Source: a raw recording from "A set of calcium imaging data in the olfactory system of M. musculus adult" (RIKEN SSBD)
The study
In vivo two-photon GCaMP imaging at several stages of the adult mouse olfactory system (sensory neurons, their axon terminals in glomeruli, mitral/tufted cells), comparing activity during nasal airflow and during odors at several dilutions.

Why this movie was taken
It is one trial of many in the odor series, not chosen for what it shows. The mouse is tracheotomized, with artificial sniffing (one cycle per 0.6 s, inferred). GCaMP3 reports calcium in mitral/tufted cells, inferred to be dendrites in glomeruli. Odor: valeraldehyde 1:100 (inferred from the file label), for 12 s; onset near 55 s is inferred from other trials, not recorded. Both panels show the same 461 x 24 µm strip, 0.66 µm per pixel (enlarged 3x). Top: fluorescence, lightly smoothed. Bottom: dF/F against the 48-53 s mean, blurred by 4 µm: black no change, red +30%, yellow +80%, white +150% or more, blue -25%, cyan -50%. 271 frames, 0.103 s apart, each averaging 3 scans, cover 48.0-75.9 s of an 81 s recording. Motion and bleaching are uncorrected and detector offset is not subtracted, so drift or focus shifts can mimic signal changes.

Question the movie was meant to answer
Does mitral/tufted cell calcium change around the odor exposure, and if so where, when and in which direction?

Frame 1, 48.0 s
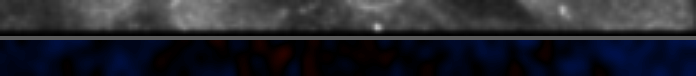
Mitral and tufted cells are the olfactory bulb's output neurons, and this strip probably crosses their apical dendritic tufts in several neighbouring glomeruli. The GCaMP3-labelled neuropil forms broad bright domains separated by dimmer territory, as expected if each tuft fills its own glomerulus and the surrounding juxtaglomerular cells lack the reporter. A few compact bright points could be thick dendrites cut in cross-section or small cell bodies.

In the mouse bulb, each glomerulus collects axons from sensory neurons sharing one odorant receptor. Their glutamate depolarizes the tufts, and calcium enters through NMDA receptors and voltage-gated channels, while periglomerular and granule cells supply inhibition. An odor can therefore excite some glomeruli and suppress others. Sensory neurons also respond to the pressure of airflow, so artificial sniffing alone may drive rhythmic input. Valeraldehyde, an aliphatic aldehyde, will test how odor input adds to that drive.

For now the tufts are at rest or only weakly active, some seven seconds before the inferred odor onset. Calcium signal sits slightly below its baseline mean toward both ends of the strip and marginally above it in small central patches. Such shallow deviations could be a phase of the sniff cycle, spontaneous activity, noise or slight movement; one frame cannot separate them.

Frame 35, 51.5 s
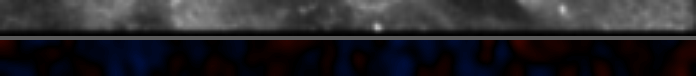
The tufts show no sustained change in calcium, but some are already following the artificial sniff. Between 48.0 and 51.5 s, before the inferred odor onset, calcium in the opposite-end domain, the central domain and the dim neuropil beside it rises and falls together about once every 0.6 s, by only about 2 to 3% either side of baseline. The broad domain barely takes part. In other work, clean airflow alone entrains mitral and tufted cells, at least partly because sensory neurons sense pressure [PMC3027679, PMC7378796], so this is probably airflow-driven input. A tiny tissue movement with each cycle could add to it, though the uneven spread across domains argues against that as the whole cause.

The end domain beyond the compact bright point also makes one slower excursion of its own. It rises across most of its width from 48.8 s, averages about +9% at 49.0 s, and is slightly below baseline by 49.8 s. Because it outlasts one sniff and spares neighbouring domains, spontaneous activity shared by tufts of one glomerulus is plausible. In other work, gap junctions and glutamate spillover synchronize sister mitral cells. Its small size means local movement remains possible.

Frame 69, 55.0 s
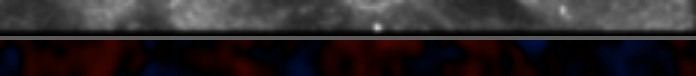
The tufts still show no odor response by 55.0 s, about when valeraldehyde is inferred to arrive, but the end domain beyond the compact bright point rises again. It averages about +10% at 53.8 s, stays slightly raised until 54.4 s, and is back near baseline by 55.0 s. A similar rise came about five seconds earlier. Recurrence in one domain fits occasional shared bursts among sister tufts, probably spontaneous, because five seconds is far longer than one sniff. This one starts at the peak of the airflow rhythm, so airflow may help trigger it.

The opposite-end tufts keep cycling with the artificial sniff by about 2%, and their small rise at 55.0 s is one more beat of that rhythm. The rhythm is weaker and less regular in the other domains during these seconds, though the centre and end domain both reach a peak at 53.8 s. The glomeruli therefore share an airflow beat but differ in how strongly they follow it. Small movement with each cycle could still contribute.

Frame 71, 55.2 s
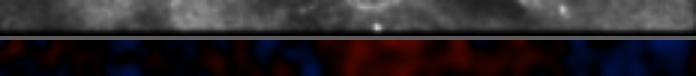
The tufts of the central domain may be beginning to respond: near baseline at 55.1 s, they rise together at 55.2 s across about 55 µm, with a weaker extension toward the compact bright point. The rise averages only about +6% and occupies a single frame, so it barely exceeds the earlier airflow beats of up to about +5%. It also comes some 0.3 s before the next beat of that rhythm should peak, which makes odor a little more likely than airflow alone. A jump within about 0.1 s is plausible for GCaMP3 during a synchronized burst, and its timing fits the inferred valeraldehyde onset, but only persistence would point to odor drive.

The end domain beyond the bright point moves the other way, to about -4%. That is within the range it visited before the odor, so it needs no inhibition to explain it. The bright points hold position, arguing against a large sideways shift, though a small focus change remains possible.

The opposite-end tufts fall back from their rise at 55.0 s, as expected after an airflow beat.

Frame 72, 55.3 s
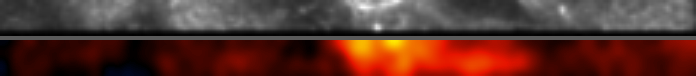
The central tufts are now firing together strongly enough to load with calcium: the faint rise at 55.2 s was its start, and within one frame it climbs to about +80% at its strongest. The ring-like neuropil there brightens while the compact bright points hold position, so sideways movement is an unlikely cause. Receptor axons are probably releasing glutamate onto sister dendrites, with spikes and NMDA receptors adding calcium. The timing suits valeraldehyde, but an unusually strong airflow response remains possible until we see whether it lasts.

The active zone spans about 130 µm, ending abruptly on one side and extending more weakly, at roughly +20 to +40%, through dimmer neuropil toward the compact bright point. That extension could be part of the same glomerulus or a second, sparsely labelled one.

The other domains are already rising faintly, to about +10% in the end and broad domains and less at the opposite end. These increases could be the start of recruitment, weak shared drive, scattered light or a small focus change.

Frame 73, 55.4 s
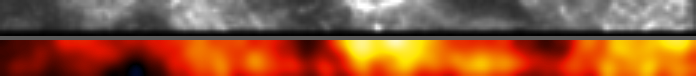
Tufts in several glomeruli are now being recruited, about 0.1 s behind the central domain. The end domain beyond the compact bright point climbs from a slight rise to roughly +50 to +80%, and the broad domain on the other side of the centre reaches about +25 to +55%. The opposite-end tufts join weakly, at about +15%. The centre keeps loading with calcium, averaging above +70% and exceeding +100% in places. The faint increases at 55.3 s therefore now look like the start of this recruitment rather than scattered light.

Gaps between domains brighten least, averaging about +20%, and a small patch toward the opposite end does not yet rise, so a uniform brightness change cannot explain the pattern. The compact bright point looks less distinct mainly because the dendrites around it brighten; the tissue shows no sideways shift large enough to matter.

Concentrated valeraldehyde probably activates many receptor types, with the most sensitive or strongly driven glomerulus leading. Dendritic spiking may help calcium climb so steeply. A strong sniff remains an alternative until persistence is clear.

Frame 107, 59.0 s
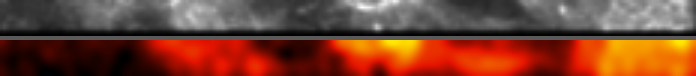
The tufts answer the odor with a train of calcium pulses, about one per artificial sniff, on a raised floor that adapts over a few seconds. All domains peak together near 55.6 s. The second pulse, near 56.1 s, is larger in the central and end domains, which average about +110% and +140%, with the strongest spots at +150% or more. In the broad and opposite-end domains the first pulse is already the largest, about +75% and +30%, so adaptation or recruited inhibition holds them back sooner.

Each pulse then unloads only partly before the next. The central domain's peaks shrink to about +60% by 58.5 s and its troughs to about +30%. The end domain declines to a peak of about +80% at 57.9 s, then rebounds to about +100% at 58.5 s, so its decline is not simple adaptation. The broad domain swings between about +20 and +50%, and the opposite-end tufts fade to +5 to +10%.

Elevation across six sniffs makes a single strong sniff unlikely and continued valeraldehyde drive more likely. Sensory neuron adaptation, presynaptic inhibition of their terminals and feedback from interneurons could all cause the decline, as could an initial odor overshoot; in other work, higher odor concentrations make glutamate input to these dendrites adapt more strongly in many glomeruli [PMC8059884].

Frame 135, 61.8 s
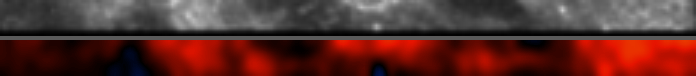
The tufts are still being driven once per sniff, and the pulses slowly weaken. Between 59.0 and 61.8 s the end domain peaks at 59.2, 59.8, 60.4, 60.9 and 61.5 s, falling from about +90% to +55%, with troughs near +30 to +45%. The central domain keeps the same beat at about +40 to +55%, dropping to +15 to +25% between pulses. The 0.6 s spacing matches the artificial sniff, so each inhalation probably brings a fresh pulse of valeraldehyde, while slow GCaMP3 decay and residual firing keep calcium above baseline.

The broad domain beats at the same rate but about 0.16 s later, so it is often rising as the centre falls. The end domain trails the centre by only about 0.04 s, and the opposite-end tufts, now pulsing by just a few percent, trail by about 0.1 s. Receptors that need more odor, slower access of odor to their part of the nose, or inhibition from earlier glomeruli could each delay a glomerulus within the sniff. The broad domain also weakens most, from peaks near +50% to about +30%. The staggered timing between domains argues against whole-field movement as the source of the pulses.

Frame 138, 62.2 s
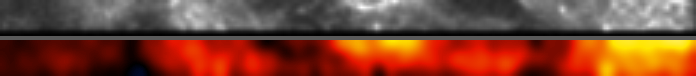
The tufts fire one more pulse of the sniff-locked train, and it shows the order in which glomeruli join each sniff. The central domain leads, climbing from an average of about +15% at 61.8 s to about +40% at 62.1 s, with its strongest part above +60%, and then levels off. The end domain peaks about one frame later, averaging just above +60% at 62.2 s. The broad domain on the other side of the centre first falls to about +15%, then turns upward at 62.2 s as the centre levels off.

A rise within about 0.3 s fits one inhalation pulse of valeraldehyde. The lag probably reflects weaker or less sensitive receptor input reaching threshold later in each sniff, or delay by inhibition. At odor onset the centre also led, but the broad domain started rising alongside the end domain, so the extra delay of the broad domain belongs to the sustained response.

Tufts toward the opposite end begin only a small rise, to under +10%, so the pulse remains glomerulus-specific in strength.

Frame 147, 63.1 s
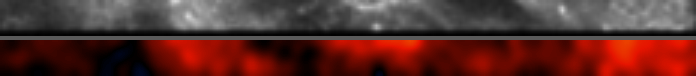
The glomeruli keep loading and unloading calcium at the artificial sniff rate, so odor drive reaches the tufts in pulses. The central domain, averaged across its width, falls to about +16% around 62.5 s, returns to about +40% by 62.7 s and falls again by 63.1 s. Its troughs lie about 0.6 s apart. Calcium stays above baseline between pulses, probably because slow GCaMP3 decay and residual firing bridge them.

The broad domain again lags, peaking near +35% at 62.3 and 62.9 s and dipping to about +17% at 62.7 s while the centre peaks. This repeated phase difference argues against whole-field focus movement, although local movement could still shape amplitudes. It probably reflects later receptor recruitment or delay by inhibition.

The dim neuropil between the centre and the compact bright point follows the centre with no measurable delay, consistent with one glomerulus or two receiving similarly timed input. The end domain follows within one frame. Successive pulses are nearly equal in the centre, so adaptation there has largely levelled off.

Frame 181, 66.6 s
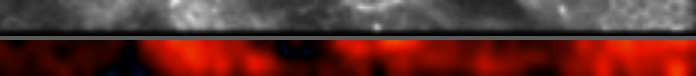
The tufts keep pulsing with each sniff, with little further adaptation about 11 s after the response began. From 63.1 to 66.6 s the central domain rises to about +40% and empties to about +17% every 0.6 s, almost unchanged from cycle to cycle. Receptor input and inhibition have probably reached a balance.

The end domain varies more: its peaks fall from about +50% at 63.3 s to +40% near 63.9 s, then recover to about +50% by 65.2 s. The centre does not share this dip, so the cause is probably local to the end domain's own receptors or inhibition rather than a change in delivered odor. The broad domain holds steady, averaging about +24% over each sniff, and still trails the centre by about 0.16 s. Its pulses are shallower than earlier, so it empties less between sniffs.

Tufts toward the opposite end continue small pulses, up to about +10%. The bright point below the central ring also pulses with its surroundings, staying at or above baseline. No part of the strip shows a clear sustained decrease while the odor response lasts.

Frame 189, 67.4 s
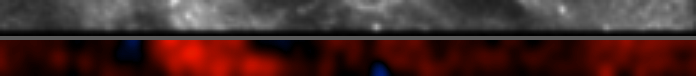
The tufts take one more sniff-sized pulse of drive, then the central and end domains empty further than at earlier troughs. Averaged across each domain, both start from about +13 to +20% at 66.7 s, jump together by 66.9 s to about +40 to +45%, begin to fall by 67.1 s and reach only about +5 to +10% by 67.4 s. Earlier troughs were about +17% in the centre and +20% or more in the end domain, so valeraldehyde drive may be ending, about 12 s after the response began. A deep trough is still possible until the next pulse is due, near 67.5 s.

The broad domain does not share this emptying. It stays at about +20 to +25% throughout, with only a weak, late crest near 67.3 s as the others fall. Its later crest could be the last inhalation arriving with its usual lag, and its independence argues against whole-field focus movement.

The bright point below the central ring falls slightly below baseline as its surroundings empty, so weak suppression, bleaching or a small shift could be surfacing there.

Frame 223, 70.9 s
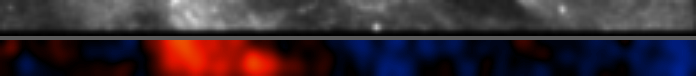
The tufts now split: drive to the central and end domains collapses as valeraldehyde probably leaves, while the broad domain responds more strongly. No new pulse reaches the centre or end domain after 66.9 s; both reach baseline by about 67.7 s and settle a few percent below it, with only a 1% airflow ripple. The broad domain instead makes a train of sniff-spaced pulses, peaking at 67.9, 68.6, 69.1, 69.7, 70.3 and 70.9 s. The largest, at 68.6 s, averages about +60%, and the last about +30%. It exceeds its pulses of the preceding ten seconds, though not its first odor pulses.

Continued pulsing means each artificial sniff still drives this glomerulus, so residual valeraldehyde acting on sensitive receptors is plausible; in other work, glutamate input to some glomeruli also outlasts the odor [PMC8059884]. But residual odor alone does not explain why pulses grow as odor leaves. Release from inhibition by the neighbouring glomeruli, or from receptor saturation, could do that; in other work, tufts of later-activated glomeruli are suppressed by earlier-activated ones [PMC12236928]. These pulses also come about 0.2 s later in the sniff than during the odor, as weaker receptor drive might produce.

The shallow deficit elsewhere could be reduced airflow-driven firing after adaptation, inhibition, or bleaching and focus drift; none of the imaging explanations accounts for the broad domain's opposite change.

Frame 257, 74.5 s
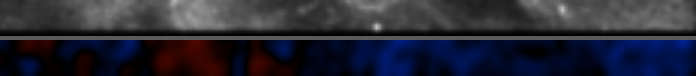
The broad domain's tufts are winding down their prolonged after-response, the last clear activity in the strip. They still beat about once per sniff: pulses average about +26% at 71.6 s and +17 to +18% at 72.2 and 72.7 s, emptying to about +10% between them, then fade to a few percent after 73.5 s. Since the largest late pulse at 68.6 s, this decline has taken about five seconds, too long for GCaMP3 unloading after one burst and explained by the repeated pulses. Receptors sensing progressively less valeraldehyde with each inhalation fit this shrinking train well. Slowly fading disinhibition, with airflow providing the beat, remains possible.

The patch on the side toward the centre pulses with the main patch and fades in parallel, suggesting uneven tuft branches of one glomerulus or two similarly driven ones.

The central and end domains stay about 4 to 7% below baseline without recovering. The gap beside the compact bright point and the opposite-end tufts stay near baseline, so the deficit follows the tissue that the odor had driven most. That favours lasting reduction in their activity over uniform bleaching or a field-wide focus change, without excluding local optical effects.

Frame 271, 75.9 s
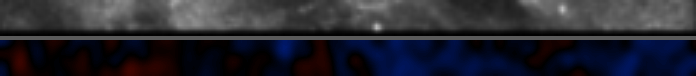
The broad domain's tufts have finished their after-response, so no glomerulus in the strip is clearly active about 20 s after the response began. Their calcium makes a last weak rise, averaging about +7%, near 74.7 s, falls near baseline by 75.0 s, and then only flickers. That rise spans the main patch and the one toward the centre, so the two probably share their drive. The opposite-end tufts are back to a small airflow ripple of about 2% around baseline, much as before the odor.

The central and end domains stay on average about 5 to 7% below baseline, and up to about 10% in their strongest parts. The dim neuropil that followed the centre during the odor shares the deficit, while the gap beside the compact bright point, which responded weakly, shows almost none. A deficit that matches the earlier odor response is hard to produce by field-wide bleaching, tilt or focus drift. Adapted receptors giving less airflow drive, or lingering inhibition, could quiet these tufts; bleaching of the brightest tufts or extra local blood flow remain possible.

Overall, the trial shows glomerulus-specific excitation, pulsed at the sniff rate, with different offsets; a small decrease afterwards is likely, its cause unproven.

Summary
Mitral and tufted cell dendrites collect receptor-specific input within glomeruli, while local interneurons restrain them; GCaMP3 reports the resulting calcium. From 48 to 55 s the tufts were near baseline, with a 2 to 3% ripple at the 0.6 s airflow rhythm, clearest at the opposite end and in the centre, and weak slower rises in the end domain near 49 and 54 s. The central domain began loading at 55.2 s, reaching about +80% at its strongest by 55.3 s; the end and broad domains followed by 55.4 s. From then on calcium pulsed once per sniff, every 0.6 s, probably as each inhalation delivered valeraldehyde. Central and end pulses peaked near 56.1 s, averaging about +110% and +140%, then shrank over several seconds to about +40 to +50%. The broad domain lagged the centre by about 0.16 s per sniff. Central and end pulses stopped after 66.9 s and calcium settled about 5% below baseline. The broad domain instead pulsed on, peaking at about +60% at 68.6 s and fading by about 75 s. Tufts toward the opposite end peaked early at about +30% and then pulsed by only a few percent. Receptor adaptation and inhibition probably shaped the decline, but neither was measured.

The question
Calcium clearly increases around the inferred odor exposure, most strongly in the central and end domains and later in the broad domain. Frames at 55.2-55.4 s show onset, 56.1 s the peak, 61.8-63.1 s the sniff-locked response, and 67.4-68.6 s the differing offsets. The roughly 12 s central and end response matches the stated odor duration, and domain-specific timing argues against uniform drift. Three other trials of the same odor start within about 0.1 s of the same time and repeat the lag and the late broad response, so these are not spontaneous events. A decrease is likely but small: after 68 s the central and end domains sit about 5% low, in the tissue that responded most, and the same deficit recurs in the other trials, whose starting brightness shows no steady loss. Local optical effects are not excluded. The movie therefore answers the question clearly for excitation and tentatively for suppression; valeraldehyde as the cause still rests on unrecorded timing without a blank-air control.

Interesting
First, within each sniff the centre led, the end domain followed by about 0.04 s and the broad domain by about 0.16 s, though at onset the broad and end domains rose together. Glomeruli may encode odor by timing within the sniff, through receptor sensitivity or inhibition. I am confident of the lag, which recurs in the other trials, less of its cause. Recorded sniff phase, several concentrations and faster imaging would test it.

Second, the broad domain's pulses strengthened as its neighbours emptied, peaking at 68.6 s and arriving about 0.2 s later in the sniff than during the odor. Residual odor could keep each inhalation effective, while release from lateral inhibition or receptor saturation could make the pulses grow; in other work, mitral and tufted cells of later glomeruli are suppressed by earlier ones [PMC12236928]. The event is clear and repeatable; the mechanism is open. Odor-concentration monitoring, imaging of receptor axon terminals and local GABA receptor block would help separate these.

Third, airflow alone seems to pace some tufts before the odor, as clean air does in other work [PMC3027679], and the ripple in the centre shrank from about 3% to 1% once the odor had gone. Strongly driven glomeruli may lose their airflow drive for several seconds, which would also explain the deficit. Confidence is moderate for the rhythm and low for the cause, because the changes are small and movement is uncorrected. Trials with airflow stopped and a calcium-insensitive reference would test it.

